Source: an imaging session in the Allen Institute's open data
# Movement flattens the summed visual input to one cortical neuron

While patterns flashed on a screen, the glutamate arriving at one neuron in the visual cortex of a resting mouse rose and fell in time with them. That wave, summed over the synapses in view, almost vanished when the mouse moved. The single synapses had not stopped following the screen. Each largely kept its own timing, but they lost a dip in release that most of them shared at rest. What remained of their separate rhythms nearly cancelled, while the total rose modestly.

The same recording shows a set of inputs whose response faded within half an hour, a few distant synapses that seem to share an axon, and a slow build-up of input on the basal dendrites before the cell fired. All of it comes from one cell in one mouse.

## The cell and the experiment

Pyramidal neurons in layer 2/3 of primary visual cortex collect thousands of excitatory synapses, from layer 4, from their neighbours, and from other cortical areas and the thalamus. Basal dendrites spread around the cell body, and an apical dendrite branches towards the brain surface. Most recordings show only the spikes that come out. Here the inputs were visible too.

The neuron, in a 16-week-old male wild-type mouse, carried two fluorescent sensors. A green one on its surface, iGluSnFR4f, reports arriving glutamate and is sensitive enough to detect single vesicles (Nature Methods 2025, PMC12904790). A red one, RCaMP3, reports the calcium that enters when the cell fires. A fast two-photon microscope watched two planes at once for about 78 minutes, with brief breaks. The lower, about 159 µm deep, held the cell body and basal dendrites. The upper, 48 µm higher, held what were probably apical branches. Depth and shape suggest a layer 2/3 pyramidal cell.

Glutamate arrived at 111 distinguishable sites on 12 stretches of dendrite, 51 basal and 60 upper. Some close neighbours are probably one synapse seen twice, and merging those within 1.5 µm leaves 70. A typical release event roughly tripled a site's brightness for 25 to 30 ms. The median site had 0.41 clear events per second, and smaller events go uncounted.

The mouse was head-fixed on a running disc during a sensorimotor mismatch protocol, in which a pattern normally moves with the animal's steps and sometimes fails to. Neither the stimulus log nor the running record was available, so nothing can be said about mismatch responses or preferred orientations. Two things could be recovered from the recording itself.

One is a stimulus rhythm. The synapses followed a 700 ms cycle in two blocks of just over six minutes, separated by 26 minutes. These were probably control blocks, in which gratings alternate with equally long grey gaps. I call the half with more glutamate the "grating" and the other the "gap". That assignment is plausible but unproven, and times within the cycle are relative to the start of the response.

The other is movement. In 78 bouts, covering 20% of the session, the brain shook and shifted in depth. Its fine pulsation, almost certainly the heartbeat, sped up from about 680 to 750 per minute. These bouts are probably running, though grooming would look similar.

## Inputs divide the stimulus cycle three ways

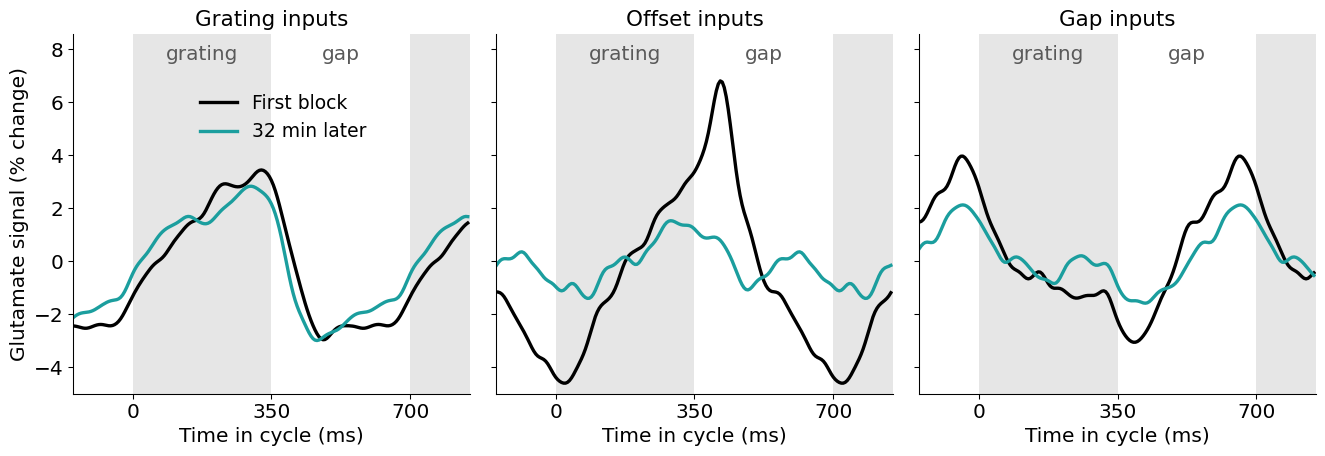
In the first block 79 of the 111 sites followed the rhythm, and in the second 69 did. None did in five equally long stretches from other parts of the session. The red signal at the same sites showed almost no rhythm, which argues against stray screen light or tissue motion as the cause.

Sorted by when they peaked, the 79 sites gave three broad kinds, shown above. Forty-four were grating inputs, whose release climbed through the grating and collapsed within about 120 ms of its end. Thirteen were offset inputs, which peaked sharply about 60 ms into the gap. Twenty-two were gap inputs, whose release built up between gratings and fell when the next one came, as if the stimulus suppressed them. The kinds shade into one another, but 81% of sites kept their label when odd and even cycles were judged separately.

More than two fifths of the responsive inputs therefore peaked outside the grating. A typical responsive site swung by 9% of its mean brightness over the cycle, while the average of all sites swung by only 3%.

The dendrites did not sort these inputs by timing. Sites 3 to 10 µm apart on one stretch had response shapes no more alike than sites on different stretches (correlations of 0.14 and 0.21). Only sites within 3 µm resembled each other, and those share light and possibly glutamate. The simplest reading is that each synapse inherits its timing from the cell that supplies it, and that unlike cells make contact side by side.

## The offset response wears away

All three kinds weakened between the blocks, but the offset inputs lost most. Their peak fell from 6.5% to 0.7% above the rest of the cycle. It shrank at all 13 sites, on seven stretches of dendrite. This is not a by-product of picking the best sites, because the first-block values come from cycles that played no part in the choice.

The mouse moved for about half of the first block and a seventh of the second, which hides a decline in the grating inputs in the figure above. In still periods alone, their response fell by about a third, that of the gap inputs by about two fifths, and the offset peak by nine tenths. The offset synapses had not fallen silent. Their resting release went only from 0.48 to 0.41 events per second.

My guess is that these axons come from cells that signal a change on the screen and habituate to it. When the loss happened is unknown, as the peak could not be measured between the blocks. Sensor wear or drifting focus may contribute, because the offset sites dimmed by 28% and the grating sites by 15%. The five offset sites that dimmed least, however, also lost their peak.

## Movement fills the gaps

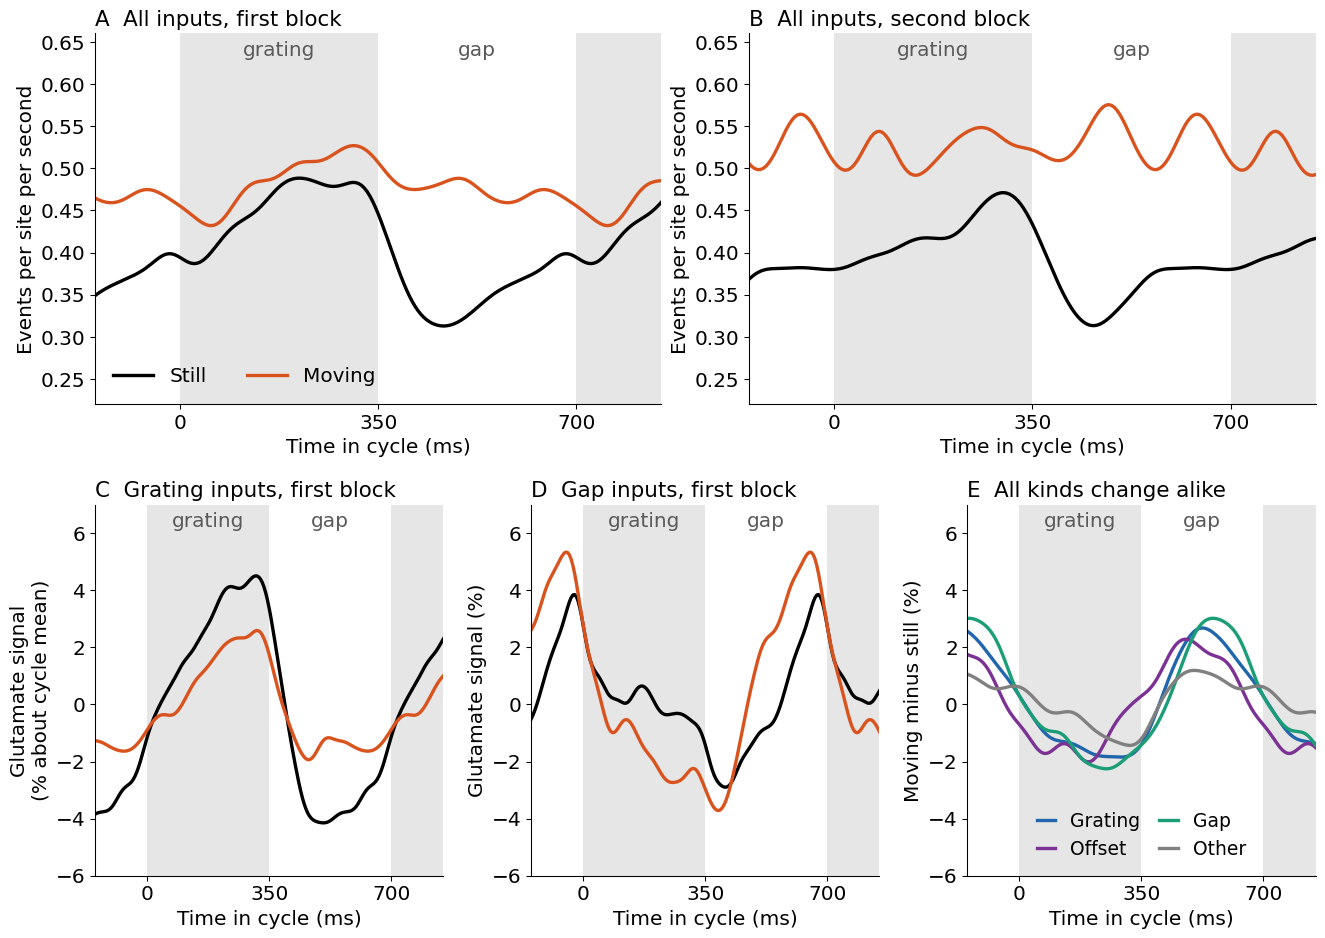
When the mouse was still in the first block, the average site had 0.49 events per second late in the grating and 0.33 in the middle of the gap. When it moved, the rates were 0.51 and 0.47 (panel A). Most of the extra release landed in the gaps. The second block repeated the pattern, with 0.45 and 0.35 in stillness and 0.53 at both times in movement (panel B).

The brightness of the sites agreed. The grating's lead over the gap fell from about 4% to under 1% in the first block, and from 2.7% to about zero in the second. None of about 500 time-shifted versions of the movement record produced so large a drop in either block. Across all the imaged membrane, including that between the sites, the wave only halved, so the flattening may be less complete for the cell as a whole.

Individual synapses still followed the screen. Their rhythm kept about three quarters of its resting size in the first block and four fifths in the second, while the rhythm of their sum kept about a fifth or less. The swing of the grating inputs halved, from 5.3% to 2.6% (panel C). At the gap inputs, the gap's lead over the rest of the cycle grew from 2.2% to 5.4% (panel D).

These look like opposite changes, but they are largely the same one (panel E). Movement tilted the balance towards the gap by 3 to 4 percentage points in all three kinds, and by 2 at the remaining sites. In all, 85 of the 111 sites tilted this way, and 77 did in the second block. Losing a shared dip after the grating makes a grating input look weaker and a gap input stronger. The part of each site's rhythm that it did not share kept about nine tenths of its size or more.

Blur from a moving brain would have weakened that private part too. In the first block the grating's lead fell on all 12 stretches of dendrite. It also fell, from 4.4% to 1.8%, at the 40 sites whose focus changed least, and it fell when possible duplicate sites were left out. Arousal may contribute apart from movement. In the first block the resting wave was twice as large when the heart beat slowly as when it beat fast, although the second block showed no such link.

Other work finds that running increases the visual responses of pyramidal cells (eLife 2016, PMC5030095), so a flatter input is unexpected. It is also known that running activates cholinergic axons in visual cortex (eLife 2024, PMC11281783) and VIP interneurons, which regulate the inhibition of pyramidal cells (eLife 2020, PMC7591255). Either could keep the surrounding network active through a lull that follows each grating at rest. That is a guess, though a change reaching most inputs at once does suggest a change of network state.

If I have the halves of the cycle reversed, the flattening stands but its meaning changes. Gratings would then suppress most inputs at rest, and movement would lift that suppression, which is closer to the familiar gain increase. Release specific to individual stimuli repeated somewhat better between blocks in the half I call the grating, but not decisively.

The cell's output did not appear to flatten. In the first block, 14 of its 20 firing events in stillness fell in the grating half, and so did 13 of 19 during movement. Those numbers are small, but they suggest that the neuron does more than add up these synapses equally. Synaptic strengths, inhibition and the thousands of unseen inputs all intervene.

## Each synapse has its own relation to movement

Across the whole session, movement raised the rate of clear events by about 17%, or by 8 to 38% depending on how events are told from noise. That average hides large opposing changes. Thirty sites released more, typically 1.8 times as often and at most 5.6 times. Twenty released less, typically at 0.73 of their resting rate and at the extreme 0.38.

These counts are cautious, because movement also shifts the focus. Slow changes in green brightness were largely mirrored in red (correlation 0.77), so brightness alone would mislead. The 50 sites are those whose event rate changed even after allowing for it.

A site's relation to movement was a lasting trait. It agreed between the two halves of the session (correlation 0.80). It also agreed between the 26-minute block, where the pattern presumably moved with the mouse, and the rest of the session (0.85). Coupling vision to locomotion thus seems to have done little to reorder the inputs. All six of the best-sampled stretches of dendrite carried both boosted and suppressed sites. The trait probably belongs to the source cells, and running is known to affect cell types unequally as early as the visual thalamus (Nature Communications 2018, PMC6242985).

The trait was linked to visual timing. In the 26-minute block, which had no 700 ms rhythm, movement raised release at the typical gap or offset input by 46% and at the typical grating input by 2%. The gap inputs therefore seem to come from cells that are generally more active when the animal moves. This reweighting of the inputs accounts for at most about a third of the flattening.

## Most synapses release independently, and a few act as twins

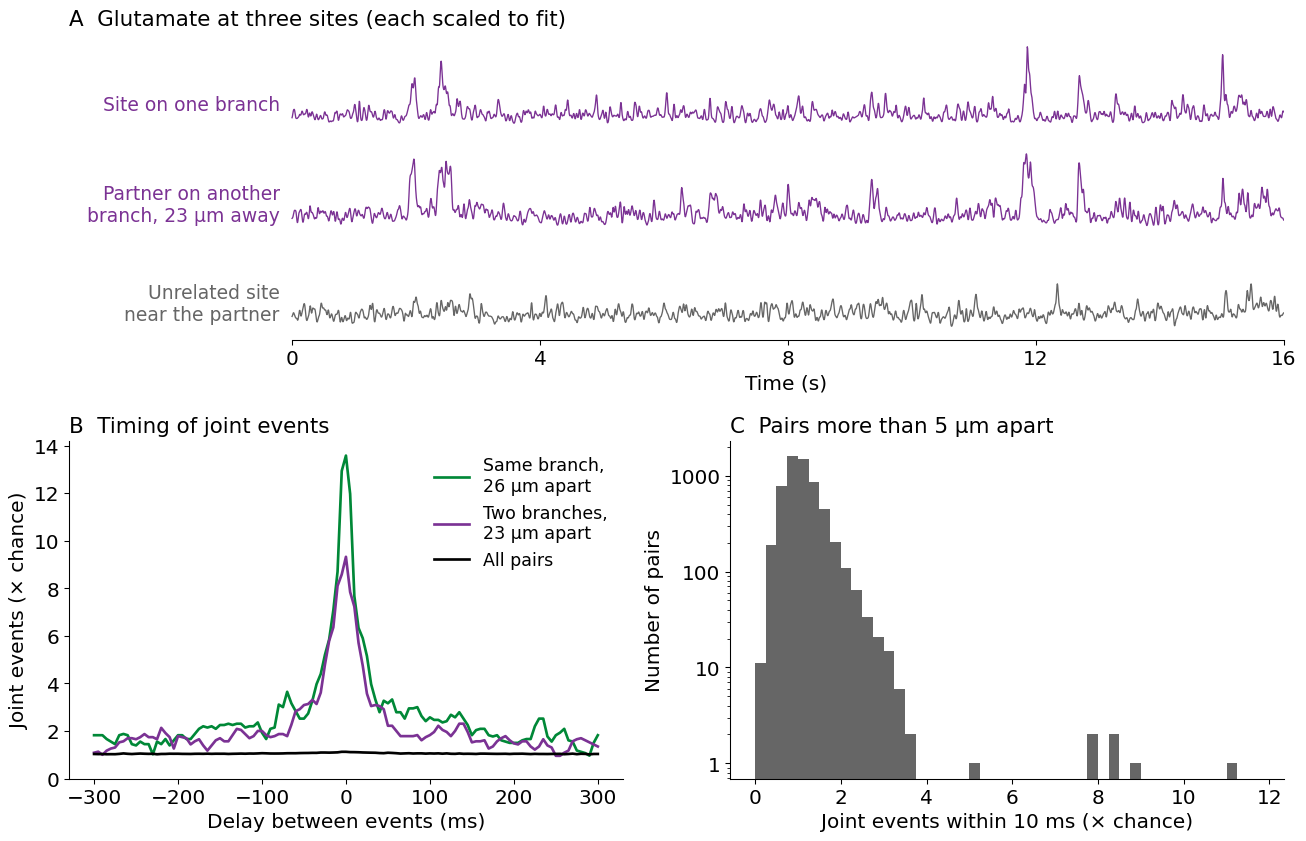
On a fine timescale the inputs were nearly independent. Among 5,857 pairs of sites more than 5 µm apart, events fell within 10 ms of each other only 12% more often than chance. Little of the sampled input came in tight, widespread volleys.

Seven pairs stood apart, at 5 to 11 times chance (panel C), and they reduce to three small groups. One joined sites 26 µm apart on a basal dendrite. Another joined two different upper branches across 23 µm, and its bursts can be matched by eye (panel A). The third spanned 17 µm of one upper branch and is less secure, because one member was sensitive to the heartbeat.

The two clearest pairs coincided with no measurable delay (panel B), in stillness, in movement and after the screen went dark. During their joint events the partners brightened by 170% or more, while the other sites in the plane brightened by 3 to 6%. A jolt of the tissue or a shared stimulus explains this poorly.

The probable cause is one axon making two contacts, an arrangement well known from cortical anatomy. Two tightly synchronised source cells cannot be excluded. Even these twins matched on only 11 to 13% of events, against about 1% by chance. That is what one would expect if each terminal releases unreliably on a shared spike, although missed events and stray signal from other axons also lower the figure.

## Basal input builds before the cell fires

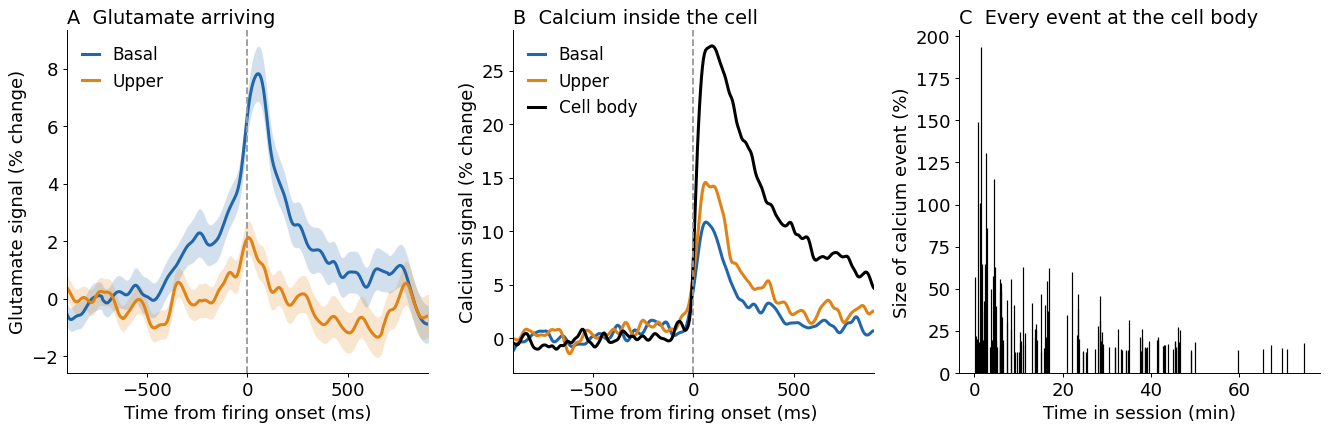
The cell body produced just 143 detectable calcium events, each probably a burst or a single spike. Glutamate at the basal sites began to climb about 350 ms beforehand (panel A). Over the last 200 ms it averaged 2.7% above baseline, well beyond what nearby moments at the same point in the stimulus cycle gave. It peaked near 8% within about 60 ms after firing began. The upper sites rose by only about 0.5% beforehand, which is within chance, and reached 2% as the cell fired.

The build-up appeared in both stillness and movement. Four basal sites, on three stretches, stood out individually, but the rest still rose by 1.9% without them. This suggests a broad, weak swell with a few strong contributors. Basal dendrites are known to receive much of the local input, so a plausible source is a group of nearby cells becoming active together with this one. That would also explain why glutamate stayed high after the cell had begun to fire.

The sampled synapses were far from deciding the matter. Their summed signal ranked a moment before firing above an ordinary moment only 61% of the time, where guessing gives 50%. Of the 100 largest basal surges, 19 coincided with firing, against about two expected by chance. The basal lead also holds only for the detected sites. Overall green fluorescence rose before firing by 0.9% in the upper plane and 0.5% in the lower, which includes the cell body, so the upper dendrites probably shared in the swell.

The output reached both levels. Calcium rose together with the cell body's on 10 of the 12 stretches, by 12% at upper sites and 9% at basal ones (panel B). This is the expected sign of spikes travelling back into the dendrites. The two upper stretches without a calcium rise may be beyond the spikes' reach or may belong to another cell.

## Input outlasts the light

The cell's detectable firing dwindled (panel C above). It produced 7.6 events per minute in the first block, about two per minute until the 50th minute, and only seven events in the remaining 28 minutes. Over the lit part of the session, release fell by only a quarter, from 0.52 to 0.39 events per site per second, and by about a sixth in still periods alone.

A firing threshold could turn a small loss of input into a large loss of output. But the calcium events also shrank, from a largest of 194% early on to no more than 31% in the second half, while the cell body dimmed. Bleaching of the red sensor, or stress from the light, could produce the same picture. The decline should not be taken as evidence of habituation.

For the last six minutes the screen appears to have been off, judging by a sudden drop in stray light. The synapses hardly registered it. Resting release went from 0.37 to 0.33 events per second, a step no larger than the one between the two preceding five-minute periods, and busy sites stayed busy (correlation 0.76). Most of the release seen on this visual neuron therefore did not need a picture. It probably reflects ongoing firing in cortex and thalamus, along with spontaneous release. Vision mainly shifted when that glutamate arrived, and movement filled its lulls and shifted which synapses delivered it.

